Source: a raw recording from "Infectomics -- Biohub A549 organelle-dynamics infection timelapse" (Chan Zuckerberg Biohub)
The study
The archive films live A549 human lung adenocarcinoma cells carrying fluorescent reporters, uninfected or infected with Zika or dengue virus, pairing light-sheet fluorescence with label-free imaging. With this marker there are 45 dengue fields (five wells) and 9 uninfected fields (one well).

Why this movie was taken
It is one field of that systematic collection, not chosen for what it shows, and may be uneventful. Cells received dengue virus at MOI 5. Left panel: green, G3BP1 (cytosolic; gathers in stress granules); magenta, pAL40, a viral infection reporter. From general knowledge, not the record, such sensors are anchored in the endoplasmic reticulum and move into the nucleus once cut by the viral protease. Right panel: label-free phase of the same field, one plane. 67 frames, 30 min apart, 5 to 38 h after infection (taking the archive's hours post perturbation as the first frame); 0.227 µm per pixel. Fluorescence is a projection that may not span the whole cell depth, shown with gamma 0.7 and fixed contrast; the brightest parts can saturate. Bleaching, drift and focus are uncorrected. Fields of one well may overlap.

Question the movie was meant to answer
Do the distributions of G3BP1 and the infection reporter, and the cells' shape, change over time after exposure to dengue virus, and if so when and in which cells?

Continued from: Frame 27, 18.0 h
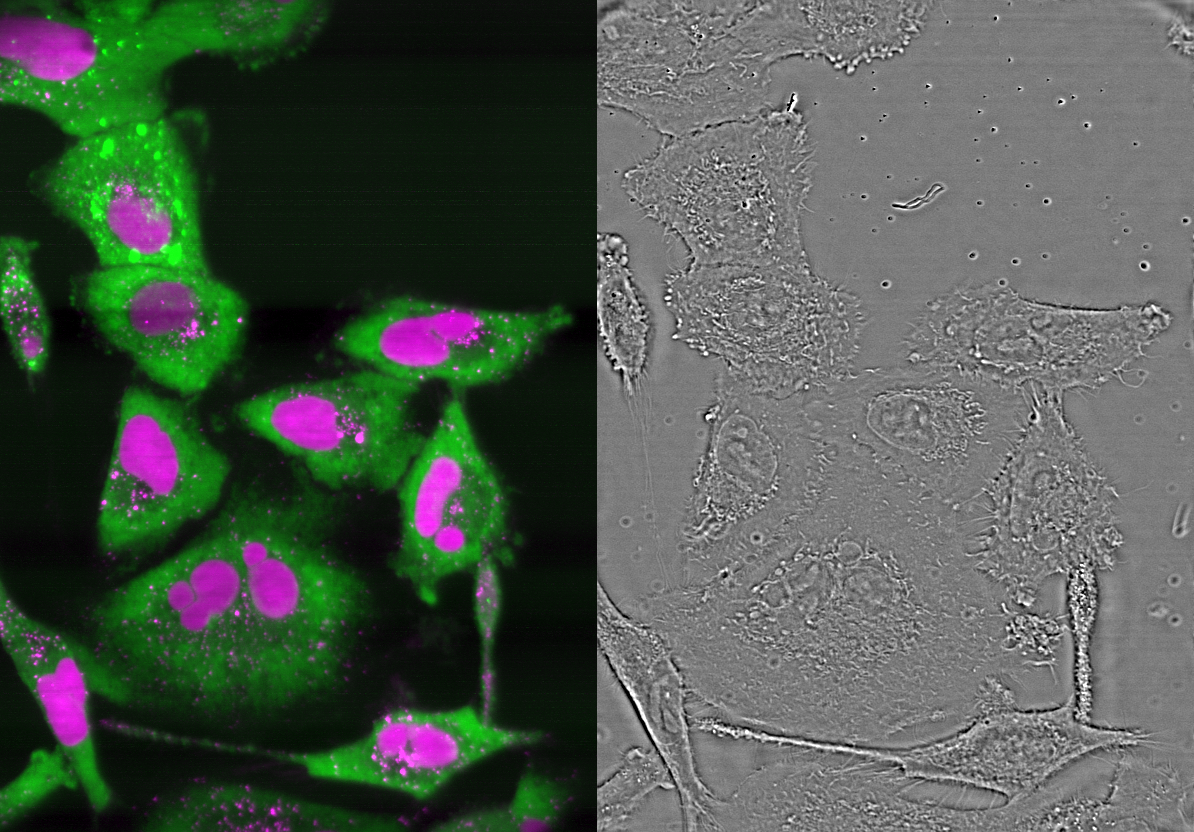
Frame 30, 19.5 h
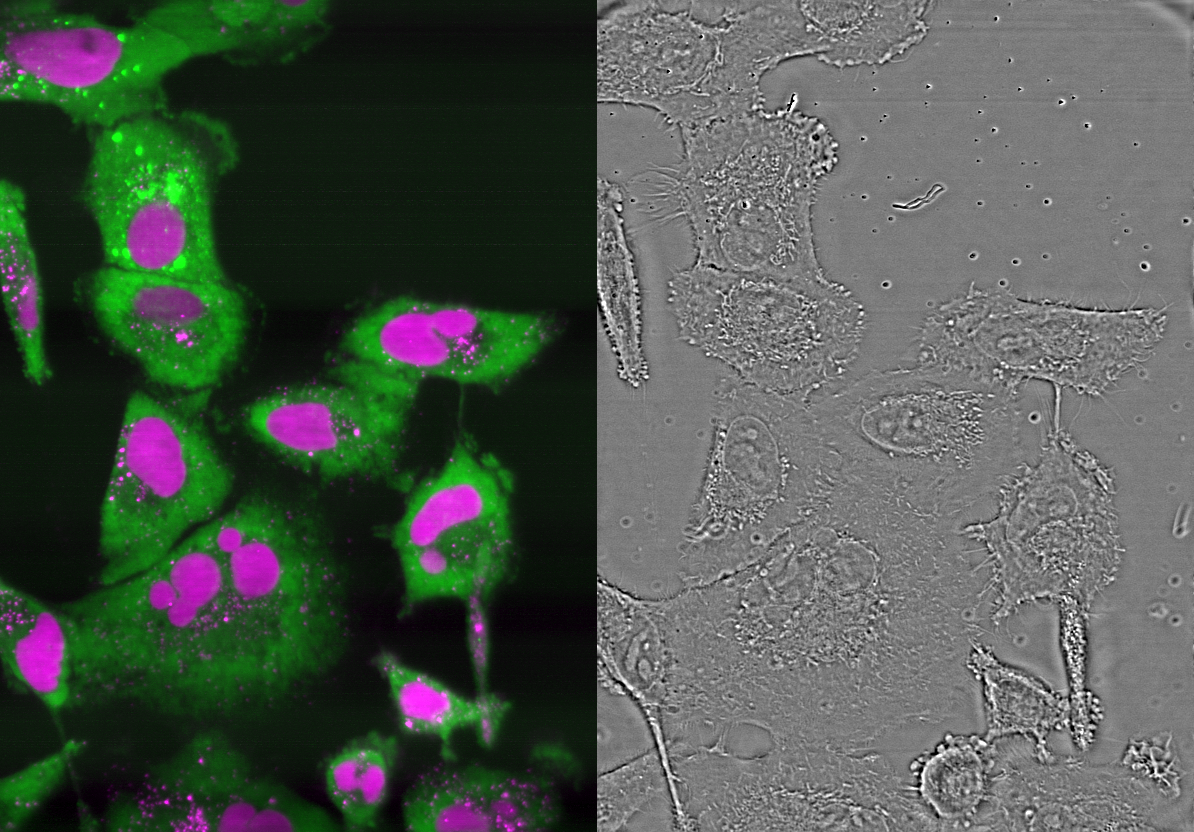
A second strongly pAL40-positive cell divides, so dengue protease activity, if that is what the reporter shows, is still not stopping the cell cycle. The tailed cell beneath the giant cell pulls in its process by 18.5 h, and pAL40 escapes into its cytoplasm as the nuclear envelope breaks down. It is a sphere at 19 h, and by 19.5 h two small daughters have pAL40-filled nuclei again, one still rounded with a lobed nucleus. Import therefore resumes within about half an hour of division, as in the first mitosis.

The stress response persists in the upper partner of the bright pair: its G3BP1 bodies remain through 19.5 h and gather beside the nucleus, perhaps by transport and fusion. The lower partner stays diffuse, with no second cycle.

In the fanning neighbour, the small nuclear body dims again, to about 70% of the main nucleus at 19 h, after being full at 18 to 18.5 h. Loss from the small body alone points to its own envelope leaking rather than to weaker import across the cell. Ruptured micronuclei generally do not recover in other work (PMC11445188), so this body may be a lobe still joined to the nucleus or an unusually well-repaired micronucleus.

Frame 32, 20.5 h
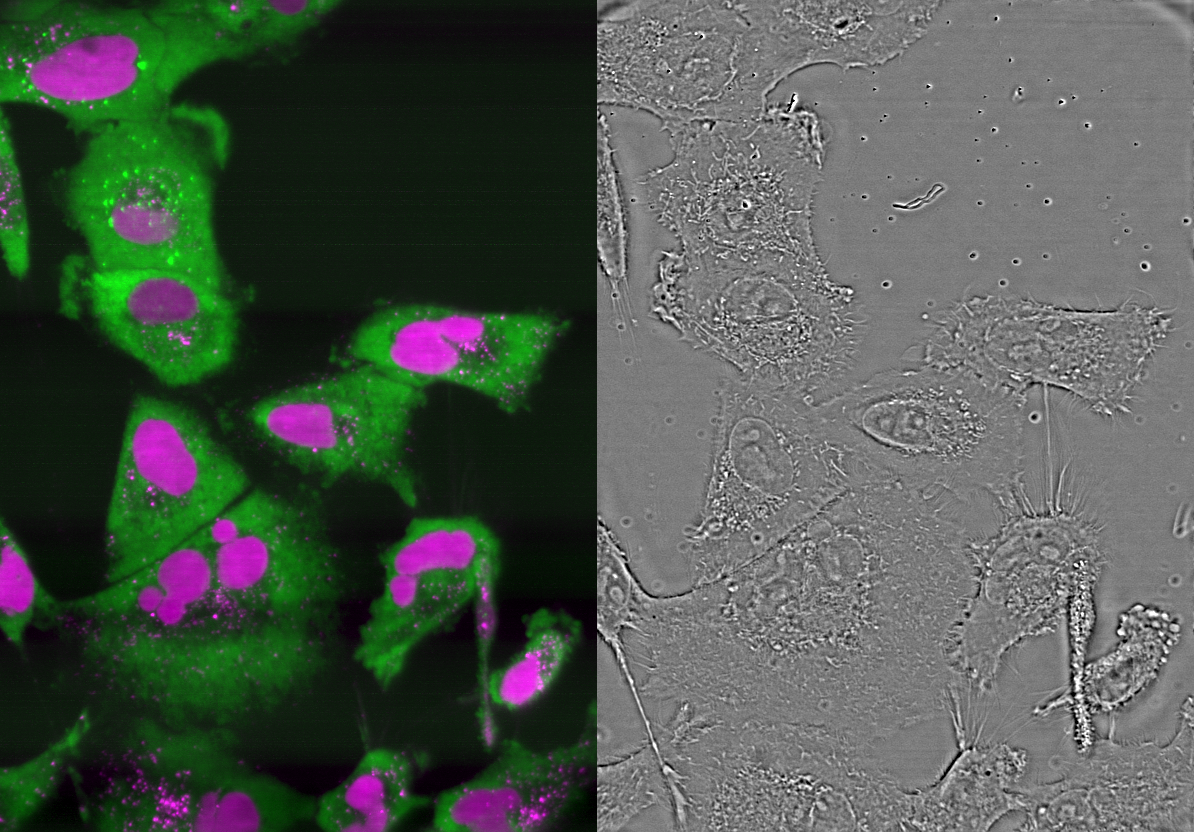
The upper partner of the bright pair is now partly resolving its stress response, more gradually than its neighbour did. Its large G3BP1 bodies give way to smaller, scattered ones by 20 h, and these remain at 20.5 h while smooth G3BP1 refills the cytoplasm between them. The condensates are probably dissolving as translation resumes, some two hours or more after forming, although disassembly is incomplete. The lower partner stays diffuse.

The fanning neighbour partly refills its small nuclear body, from about 70% of the main nucleus at 19.5 h to over 80% by 20 to 20.5 h. This speaks against a permanently ruptured micronucleus; a brief leak followed by repair fits better. The same cell detaches from the neighbour above, leaving retraction fibres, and pushes a ruffled front the opposite way.

Both recent daughters have pAL40-filled nuclei and spread by 20 h, then move apart by 20.5 h, one becoming compact and blebbed. They remain motile after division.

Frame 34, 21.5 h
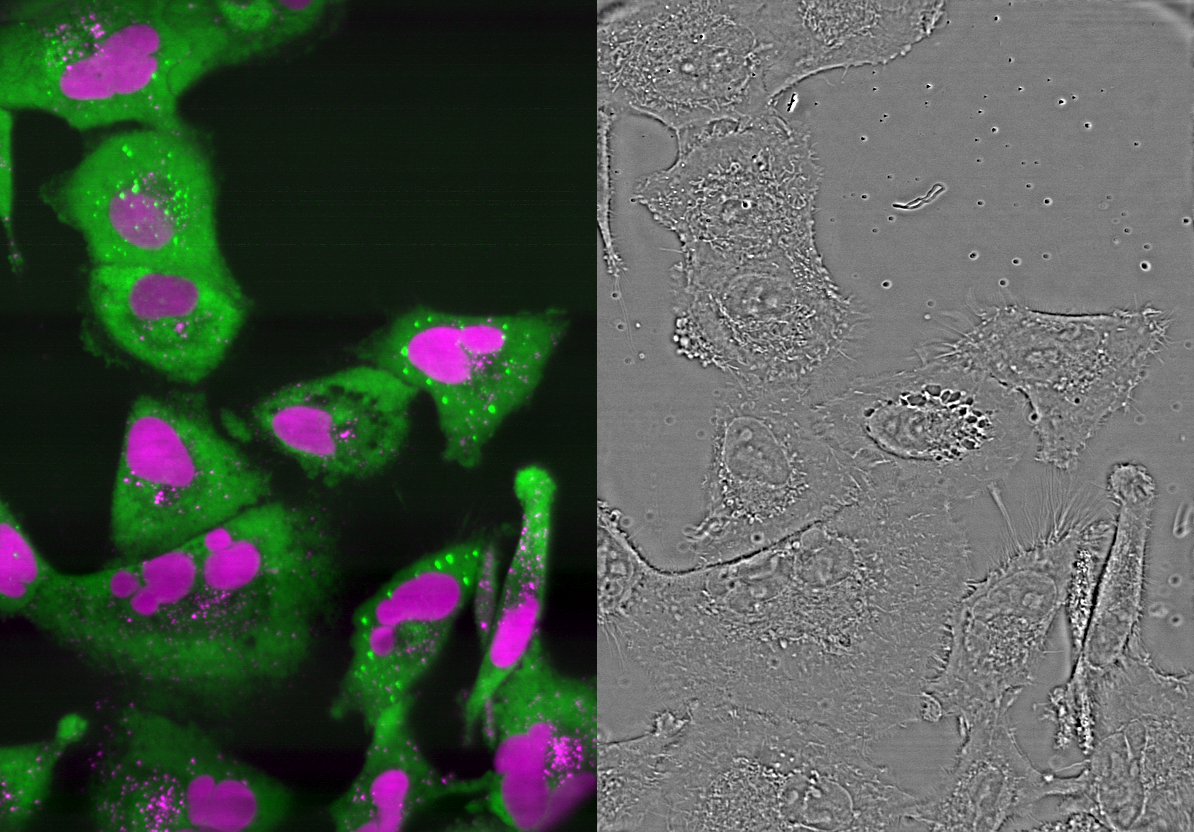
The stress-granule response now spreads to two cells with very strong nuclear pAL40. Both the fanning neighbour and the cell with the lobed nucleus, which earlier lay beyond the giant cell's tip, keep smooth G3BP1 at 21 h, then carry discrete bodies through their cytoplasm by 21.5 h. Translation initiation has probably stalled in each, perhaps through PKR, and this further weakens the idea that high reporter signal excludes granules. Their shared timing may be chance or a common stress.

In the upper partner of the bright pair, G3BP1 bodies never cleared and are again prominent beside the nucleus, so its response has persisted for more than three hours.

The cell touching the lobed one, a daughter of the 13 h division, responds differently: within half an hour a cluster of vacuoles excluding both markers surrounds its nucleus, without G3BP1 granules. Swollen endolysosomes or dilated ER could explain them; their perinuclear position makes fresh macropinosomes less likely. The compact, blebbed daughter of the later division recovers, stretching into a long spindle.

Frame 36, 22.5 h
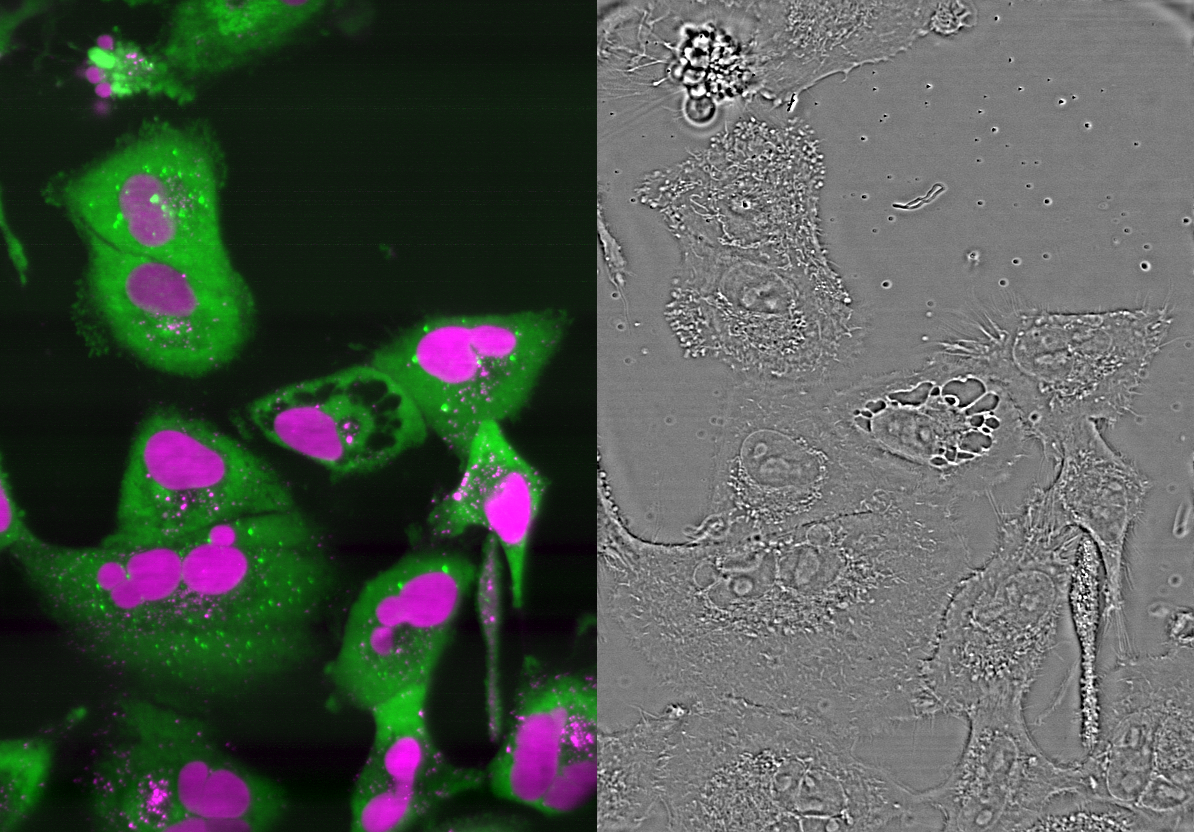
The first likely cell death in this field strikes the strongly pAL40-positive cell above the bright pair. Still spread at 22 h though drawing inward, it collapses by 22.5 h into a refractile, blebbing cluster, with several round pAL40 bodies where its large nucleus had been. Fragmentation favours apoptosis over mitotic rounding, perhaps caused by infection, though no caspase is reported.

The giant cell now joins the stress-granule response. Its smooth G3BP1 condenses into many small bodies throughout the cytoplasm by 22 h, and many remain at 22.5 h. The fanning neighbour is meanwhile losing its granules, with only a few left after about an hour, and the lobed-nucleus cell keeps a reduced number, so translation is probably recovering at different rates. These staggered responses support a separate clock in each cell.

The neighbour's marker-free vacuoles enlarge and become fewer, probably by fusion and water influx. The vacuoles crowd its cytoplasm into thin strands, yet its nucleus retains pAL40, so the nuclear envelope probably remains intact. Dilated ER and swollen endolysosomes both remain possible.

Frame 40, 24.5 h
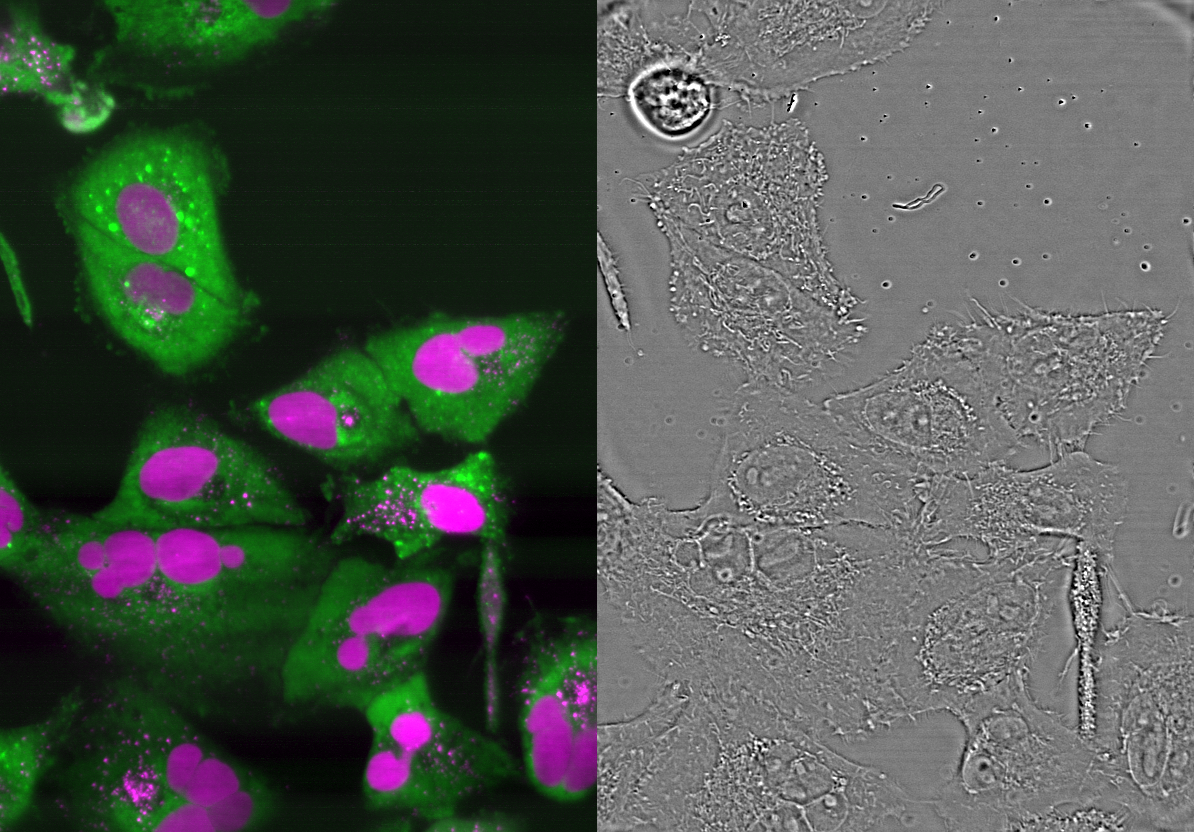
The vacuolated cell recovers, so its swelling was reversible rather than a route to death. Its marker-free compartments merge into a few large ones by 23 to 23.5 h, shrink by 24 h and are gone by 24.5 h, when G3BP1-filled cytoplasm reoccupies the space. They probably fused, then lost water or emptied outward; swollen endolysosomes fit well, though dilated ER is not excluded. Nuclear pAL40 persists throughout.

Stress-granule cycles also diverge further. The giant cell's small G3BP1 bodies become sparse by 23.5 h and are gone by 24 h, so its translation has probably restarted after about two hours. The lobed-nucleus cell loses its last large bodies at about the same time. The upper partner of the bright pair instead accumulates more and larger bodies around its nucleus, and the lower partner gains a bright perinuclear G3BP1 patch from about 24 h, possibly renewed condensation. The strongly pAL40-positive daughter becomes clumpy in G3BP1 at its edge from 24 h, possibly a first response, although thick ruffles could look similar.

The dying cell stops blebbing and becomes a refractile sphere, its compact pAL40 body fading by 24.5 h, consistent with nuclear breakdown or leakage.

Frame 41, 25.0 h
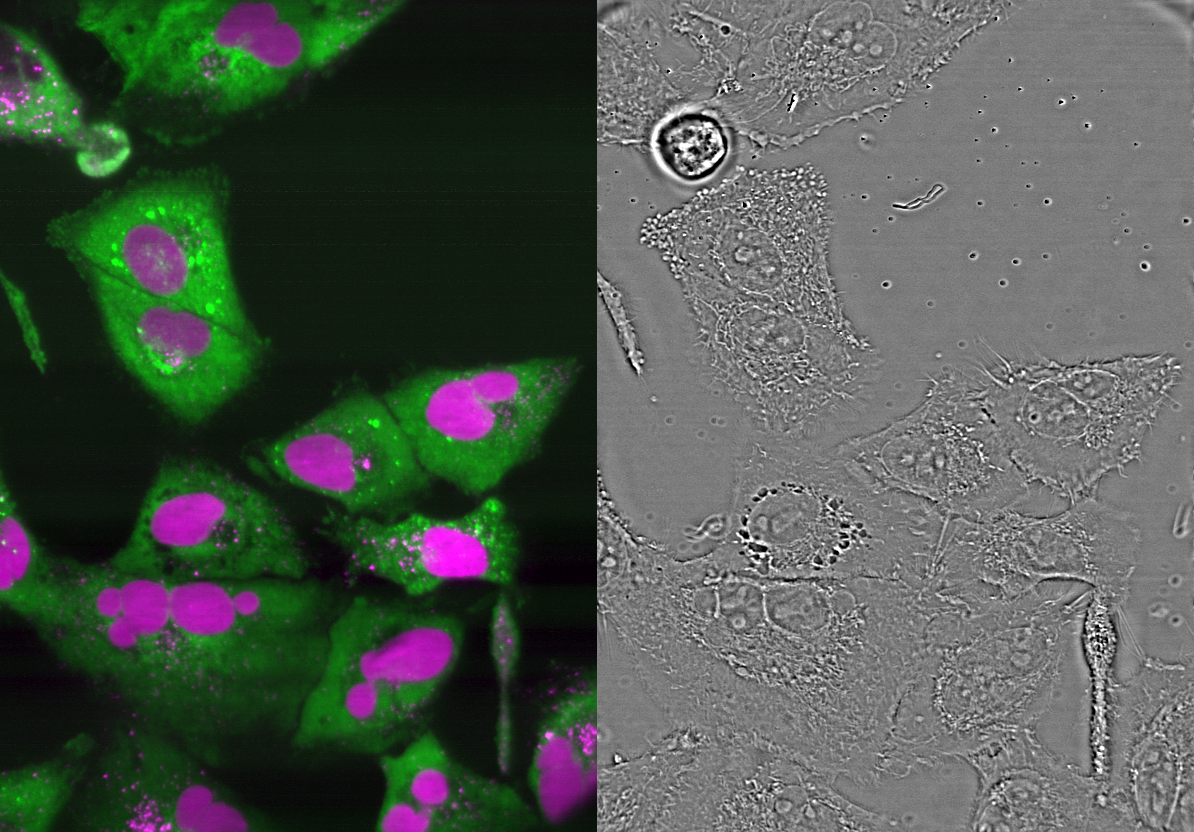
Perinuclear vacuolation, seen earlier in the cell touching the lobed one, now begins in a second strongly pAL40-positive cell, just above the giant cell. The two are sisters, born together at the 13 h division, so this response came to them some three and a half hours apart. Within half an hour a ring of small compartments surrounds the second sister's nucleus, distinct in phase and matched by small holes in both markers. Swollen endolysosomes or dilated ER are likely; lipid droplets would also exclude both markers. Its nuclear pAL40 stays sharply bounded, so the envelope is probably intact.

The sister that recovered from vacuolation now condenses G3BP1 into small bodies, mostly in its outer cytoplasm. Vacuolation and stress granules therefore occurred at different times in this cell, though a shared stress could still drive both.

The strongly pAL40-positive daughter's G3BP1 clumps spread from its edge through the cytoplasm, making true granules more likely than thick ruffles. The upper partner of the bright pair keeps its bodies around the nucleus, the lower keeps its perinuclear patch, and the giant cell stays diffuse. The dead cell remains a refractile sphere.

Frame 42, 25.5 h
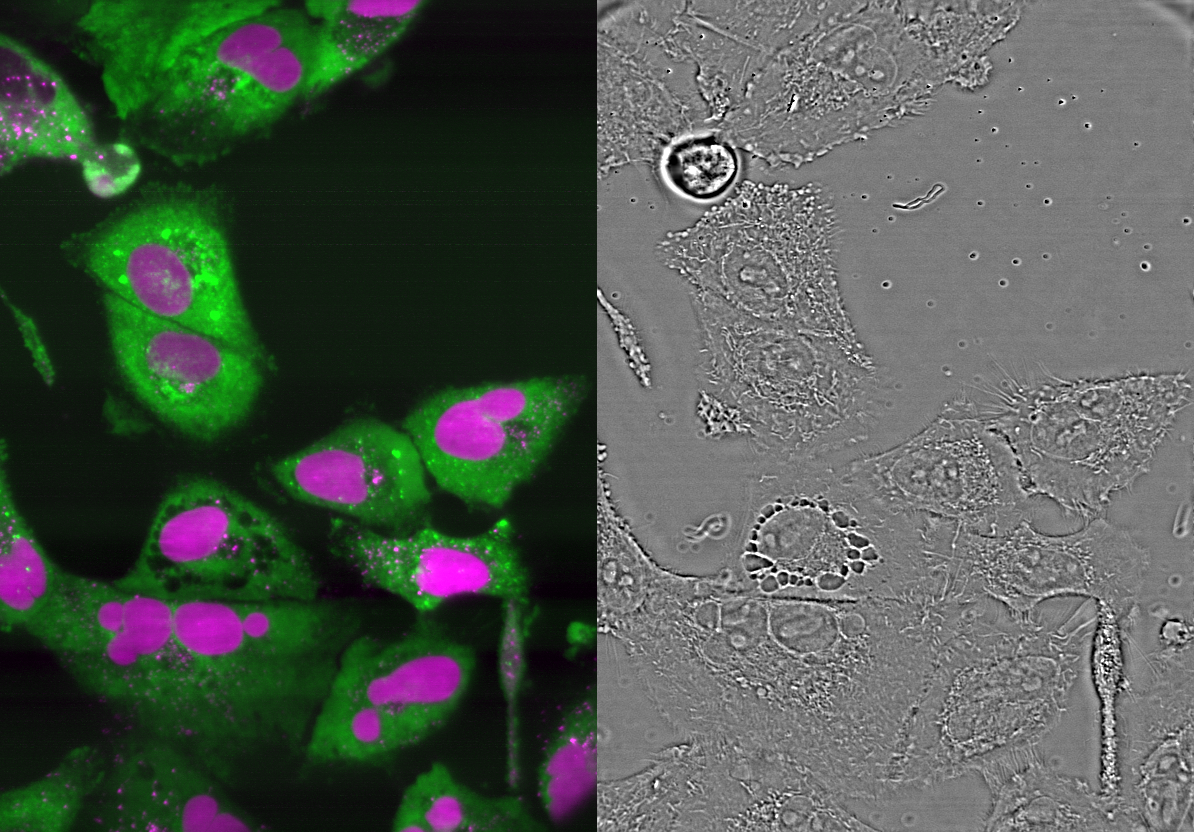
The vacuoles in the cell just above the giant cell are swelling, probably by taking in fluid. Within half an hour the small, dark compartments ringing its nucleus become rounded, clear-centred chambers, and the matching holes in G3BP1 widen. Such rapid growth argues against the lipid droplets I allowed earlier. Homotypic fusion plus water influx into endolysosomes is likely, though dilated ER remains possible. Nuclear pAL40 stays sharply bounded, so the nuclear envelope is probably intact, and the course so far resembles the earlier vacuolation in its sister, which reversed.

The lobed-nucleus cell, whose last large granules faded at about 24 to 24.5 h, condenses G3BP1 again into fine bodies scattered through its cytoplasm. This is probably a second stress-granule round, beginning some four hours after the first, as expected if translation can stall repeatedly. Its previously vacuolated neighbour keeps its bodies, and so do the strongly pAL40-positive daughter and the bright pair's upper partner; the lower partner keeps its perinuclear G3BP1 patch. The vacuolating cell and the giant cell form no clear granules.

